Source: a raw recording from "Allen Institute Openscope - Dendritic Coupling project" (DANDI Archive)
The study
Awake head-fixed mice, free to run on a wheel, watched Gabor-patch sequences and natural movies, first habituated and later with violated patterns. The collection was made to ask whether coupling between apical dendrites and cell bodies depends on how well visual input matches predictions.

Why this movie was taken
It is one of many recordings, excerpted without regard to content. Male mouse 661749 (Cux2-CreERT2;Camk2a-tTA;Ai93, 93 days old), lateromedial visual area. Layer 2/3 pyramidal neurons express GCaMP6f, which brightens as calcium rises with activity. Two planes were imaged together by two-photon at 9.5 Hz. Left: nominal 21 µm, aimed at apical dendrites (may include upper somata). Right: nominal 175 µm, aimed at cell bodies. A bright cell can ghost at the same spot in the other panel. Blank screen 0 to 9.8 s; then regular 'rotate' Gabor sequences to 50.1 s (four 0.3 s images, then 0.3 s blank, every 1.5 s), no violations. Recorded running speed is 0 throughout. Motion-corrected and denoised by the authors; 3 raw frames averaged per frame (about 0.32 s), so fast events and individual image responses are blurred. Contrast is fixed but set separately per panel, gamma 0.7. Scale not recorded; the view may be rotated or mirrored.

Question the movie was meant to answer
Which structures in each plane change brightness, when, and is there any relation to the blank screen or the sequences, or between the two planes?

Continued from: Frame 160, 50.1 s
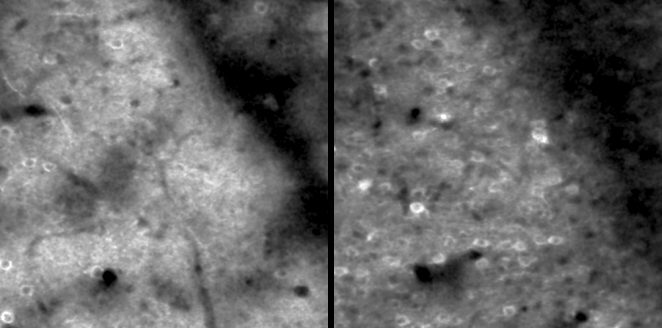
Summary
Layer 2/3 pyramidal neurons integrate feedforward, local and feedback input. Spikes open calcium channels, and GCaMP6f reports the rise and its clearance. Here, a few cells at a time fired brief bursts. Under the blank screen, one deep soma was saturated at 0.0 s and fading by 2.5 s, another filled at 1.9 s and cleared by 5.0 s, and a shallow soma and its attached process brightened together at 7.6-7.9 s.

Deep bursts continued through the sequences at the same overall rate, about two onsets per second. Loose groups rose at 11.0-11.7, 16.4, 25.5-25.8 and 49.8 s. One lower-cluster soma first burst as the sequences began, at 9.8-10.4 s, and again more weakly just after later starts (12.9, 16.1, 18.9, 22.1, 28.1, 38.5 s).

Beneath these bursts, the diffuse neuropil rose and fell in both planes together, with surges at 8.8, 25-26 and 35.9-36.6 s and troughs near 17.5 and 30.8 s. Single shallow neurites flashed rarely: a branched one at 0.0 and 4.4 s, a long process at 29.9 s, segments at 35.0-35.9 s. One shallow soma flashed at 24.9 s and saturated at 36.3-36.9 s.

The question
Largely answered for what changes and when: mostly single deep somata, several shallow somata, occasional neurites, and the neuropil of both planes. Most bursts ignored the stimulus. The exceptions were the onset cell, which fired within about 0.3 s of some sequence starts, and a small 1.5 s rhythm in the shallow neuropil, highest 0.6-0.9 s after each start. The deep neuropil leaned the same way, but not convincingly. Averaging and few repeats could hide weak or sparse responses in other cells.

Between planes, the neuropil swings were closely correlated (r about 0.86) on the blank screen and during sequences, though crosstalk may contribute. Soma-neurite coupling stayed unproven: the neurite above the soma that burst at 34.7 s rose about 0.3-0.6 s later, with unrelated segments, and the oblique process above the 38.8 s burster did not follow its bursts. Parentage is untraced, and without violations the prediction hypothesis is untested.

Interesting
1. One deep soma marks sequence onsets with a response that fades and skips repeats. Adaptation to the repeated first image, or tuning to only some sequences, could explain it. I am fairly confident of the locking, not its cause. Aligning its full-session trace to each image's identity would test this.

2. The neuropil is collective where somata are sparse. In primary visual cortex it is also coherent and more reliable than neighbouring cells (PMC5519560). It may carry shared input that few neurons turn into spikes, although the weak shallow rhythm was absent from a 'fixed' block in the same mouse. Labelling axons and dendrites separately would show the source.

3. A shallow soma fired at 24.9 and 35.9-36.9 s, and a deep soma almost beneath it followed about 0.6 s later each time. This could be successive recruitment or chance; at 48.2 s the deep cell fired alone. My confidence in a link is low. Correlating both over the full session would test it.

4. Somatic bursts often had no visible shallow partner. In layer 5 cells of primary visual cortex, at least 40% of somatic transients attenuate on the way to the tuft (PMC6974354), so silence above a soma need not mean a missing dendrite. Tracing cells in a structural stack, then faster two-plane imaging, would separate these.

